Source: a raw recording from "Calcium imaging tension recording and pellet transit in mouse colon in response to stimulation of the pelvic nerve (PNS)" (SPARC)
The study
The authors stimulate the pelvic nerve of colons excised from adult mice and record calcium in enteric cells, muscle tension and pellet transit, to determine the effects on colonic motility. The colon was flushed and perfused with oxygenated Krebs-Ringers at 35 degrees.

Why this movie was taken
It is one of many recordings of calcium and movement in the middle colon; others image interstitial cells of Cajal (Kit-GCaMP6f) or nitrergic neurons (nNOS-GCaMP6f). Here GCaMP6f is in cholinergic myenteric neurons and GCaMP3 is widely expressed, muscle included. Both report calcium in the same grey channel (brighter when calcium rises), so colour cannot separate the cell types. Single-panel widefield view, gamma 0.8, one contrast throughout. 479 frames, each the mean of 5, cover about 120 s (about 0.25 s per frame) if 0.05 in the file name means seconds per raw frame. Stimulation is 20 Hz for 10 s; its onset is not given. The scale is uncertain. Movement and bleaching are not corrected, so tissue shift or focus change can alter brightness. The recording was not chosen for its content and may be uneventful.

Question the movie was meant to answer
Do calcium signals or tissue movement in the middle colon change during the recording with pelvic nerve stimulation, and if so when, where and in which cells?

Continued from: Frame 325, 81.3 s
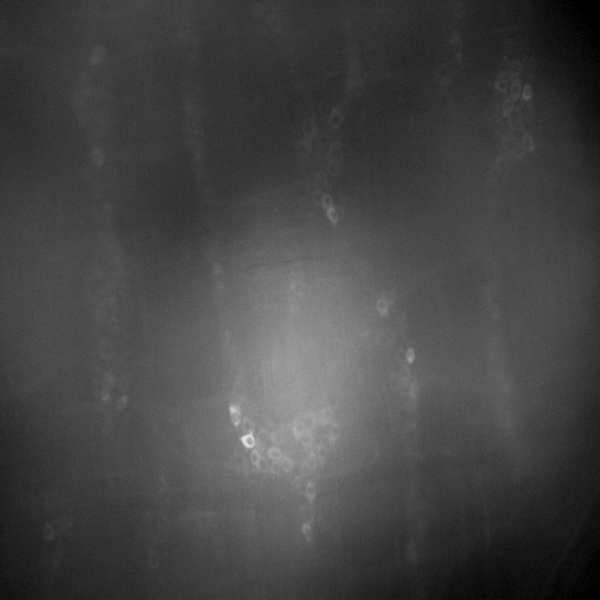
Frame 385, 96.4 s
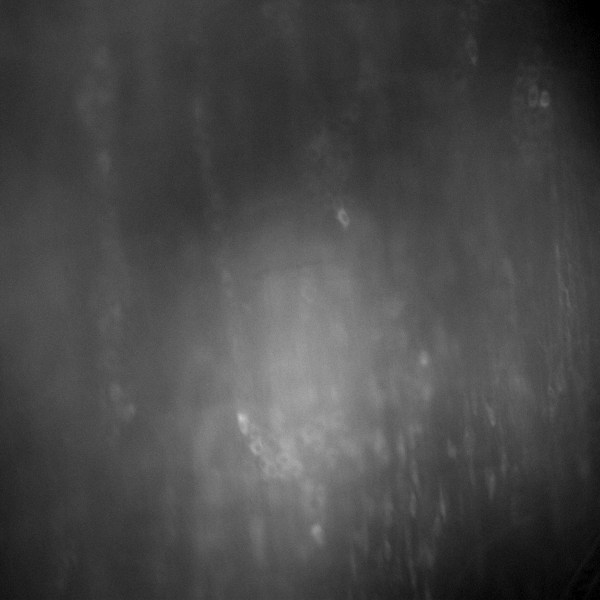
The circular muscle keeps its phasic rhythm, while individual myenteric neurons brighten and dim on their own schedules. Waves pass at about 84, 90 and 96.4 s, roughly 6 s apart, with spindle cells and streaks parallel to the chains on the dark-corner flank. The cells seen at 88.9 and 91.4 s belong to the same bout. Brightening is now nearly simultaneous across the field rather than taking 3 s to cross, so these waves travel faster, or start closer to this patch, than those before the contraction. Somata stay fairly sharp through the first two, favouring calcium over refocusing. The ganglia shift only slightly.

The soma that lit up at 81.3 s stays bright at 83.8 s, dims near 86.4 s, brightens again from about 89 to 91.4 s and looks ordinary by 93.9 s beside similarly sharp neighbours, which strengthens the case for intermittent firing. A soma in the narrow tail of the same ganglion brightens from about 86 to 91 s and then fades. The muscle bout at 96.4 s occurs with the first neuron dim, so its firing does not appear to drive every bout. In other mouse colons, most cholinergic neurons likewise fire out of step with phasic movements between contractions (PMC11937701).

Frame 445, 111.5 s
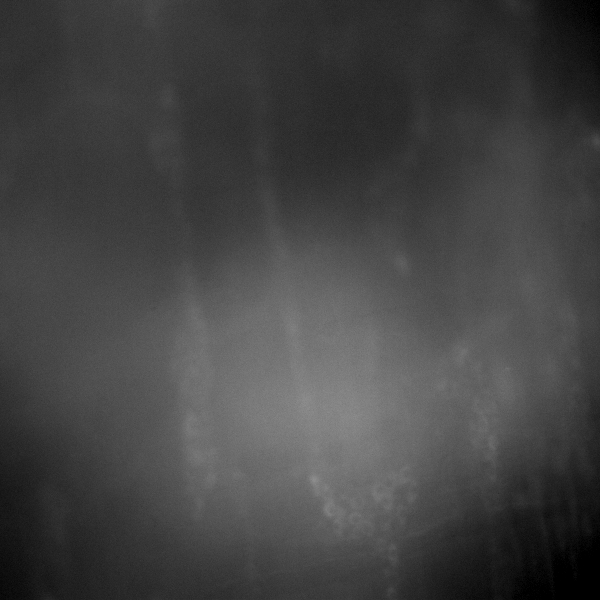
The circular muscle fires two more phasic bouts, near 102.5 and 108.3 s, and the whole patch is then pulled along. After a quiet spell at 98.9 s, streaks light up beside the dense ganglion at 101.4 s, spread through the glow to the far flank by about 102.7 s, and reach scattered cells at the outer edge of the dark-corner flank by 103.9 s. This bout therefore spreads both ways from near the ganglion, so the starting point varies. The tissue is mostly quiet at 106.4 s. From about 107.7 s cells light up again on the dark-corner flank and then over the ganglion and far flank by 108.5 s. Some elongated cells remain over the ganglion at 109.0 s, when somata blur, so a depth shift may partly expose them.

Ganglia in neighbouring chains creep together toward the dark corner, then slide clearly along their chains after 109.0 s. Contraction elsewhere or recoil could do this.

One ring-shaped neuron at the ganglion's edge brightens by 101.4 s and stays bright at 103.9 s, plausibly firing. By 111.5 s it resembles its refocused neighbours, though leaving the glow also dims it. No shared neuronal recruitment is seen.

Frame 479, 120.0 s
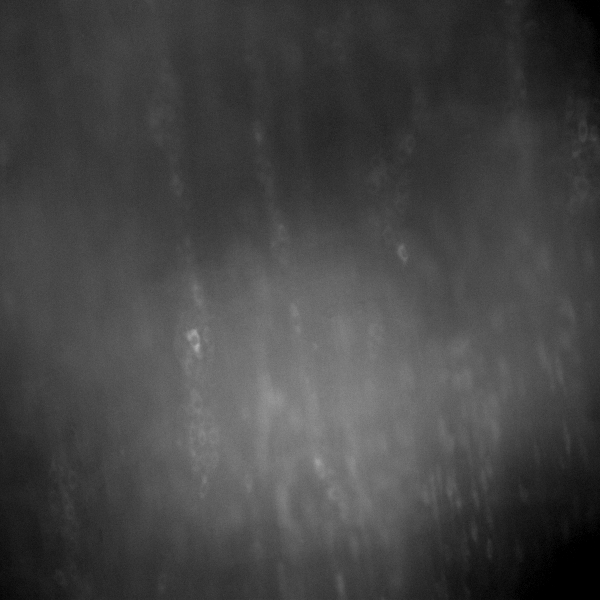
The circular muscle fires two more calcium bouts, each appearing first on the dark-corner flank. Probable muscle cells light up there by 113.0 s, then across the glow at 114.2 s, and are almost quiet by 117.2 s. The sequence repeats at 118.5 and 120.0 s. This supports a shared direction and a rhythm of about 6 s, consistent with pacemaker-driven coupled muscle, though the dense ganglion's softening also exposes cells. The chains shift toward the active flank by 113.0 s, return by 117.2 s and start back by 120.0 s, so these bouts probably pull the wall locally.

One neuron in the left chain brightens by 118.5 s and more by 120.0 s. Its sharp ring-shaped neighbours stay dim, so firing is likely. A probable neuron near the flank stands out only at 118.5 s.

The recording ends in the same state in which it began, with rhythmic muscle waves and isolated neuronal activity. The broad recruitment and fast muscle pulses of the large contraction have not returned, so the tissue has recovered from that episode.

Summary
The colon passes from quiet rhythm through one large contraction and back. At first, probable circular muscle waves cross from the dark-corner flank about every 6.2 s while few myenteric neurons fire. At 31.6 s a single neuron flashes, then flares again as the wall begins to move. The wall is pulled nearly half a field width away from the dark corner by 38.4 s, then swept back further in the opposite direction by 43 s. Tissue light rises in two steps, peaking near 39.2 and 47.4 s, the second at almost twice the opening level. At 43.2 s, somata along all visible chains are bright, showing broad neuronal recruitment. Fast pulses, 0.5 to 1 s apart, ride on the muscle rise. From 57.5 to 65.5 s, seven pulses 1.1 to 1.5 s apart appear with striations crossing the chains, probably longitudinal muscle. Phasic waves resume from about 71 s and continue to the end, with neurons brightening singly.

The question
Yes: calcium and movement both change, mainly from about 31 to 67 s. Circular muscle, probably longitudinal muscle, and many myenteric neurons, probably mostly cholinergic, take part. Outside the glow, soma contrast at 43.2 s is about four times its quiet level, despite motion blur. This recording alone cannot show that the pelvic nerve was the cause, because no stimulus mark or unstimulated control is available. However, three companion recordings with the same protocol show the same two-step rise, with first peaks at 37.7 to 38.7 s and main peaks at 48.7 to 49.5 s. In other work, spontaneous contractions come only about once in five minutes and pelvic stimulation evokes similar ones (PMC11937701). Such alignment makes a stimulus-timed response likely, with onset probably near 30 s. The phasic waves begin earlier and return later, so they do not require the stimulus.

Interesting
1. One neuron fires repeatedly from 31.6 s, before fast movement, and broad recruitment is seen only after movement starts. It may belong to the early-responding class activated within 1 s of pelvic stimulation (PMC11937701). I am confident of the calcium change, less of its class, since the plexus is out of focus from 37 to 42 s. A recorded stimulus mark, hexamethonium and focus tracking would test it.

2. Muscle pulses slow and shift from the contraction's peak, with circular bundles prominent, to a late train in the probable longitudinal layer. Different motor neurons could drive the layers, or circular muscle could simply relax first. I am confident of the pulses, moderately of the layer. The fast early rate lies near the sampling limit, so full-rate imaging with atropine would help.

3. Phasic waves return at nearly their earlier 6 s interval and soon become almost simultaneous across the field. Interstitial cells of Cajal may keep time through the contraction, with the leading site shifting. I am confident of the rhythm, less of its origin. Tetrodotoxin and Kit-GCaMP6f imaging during stimulation would test it.

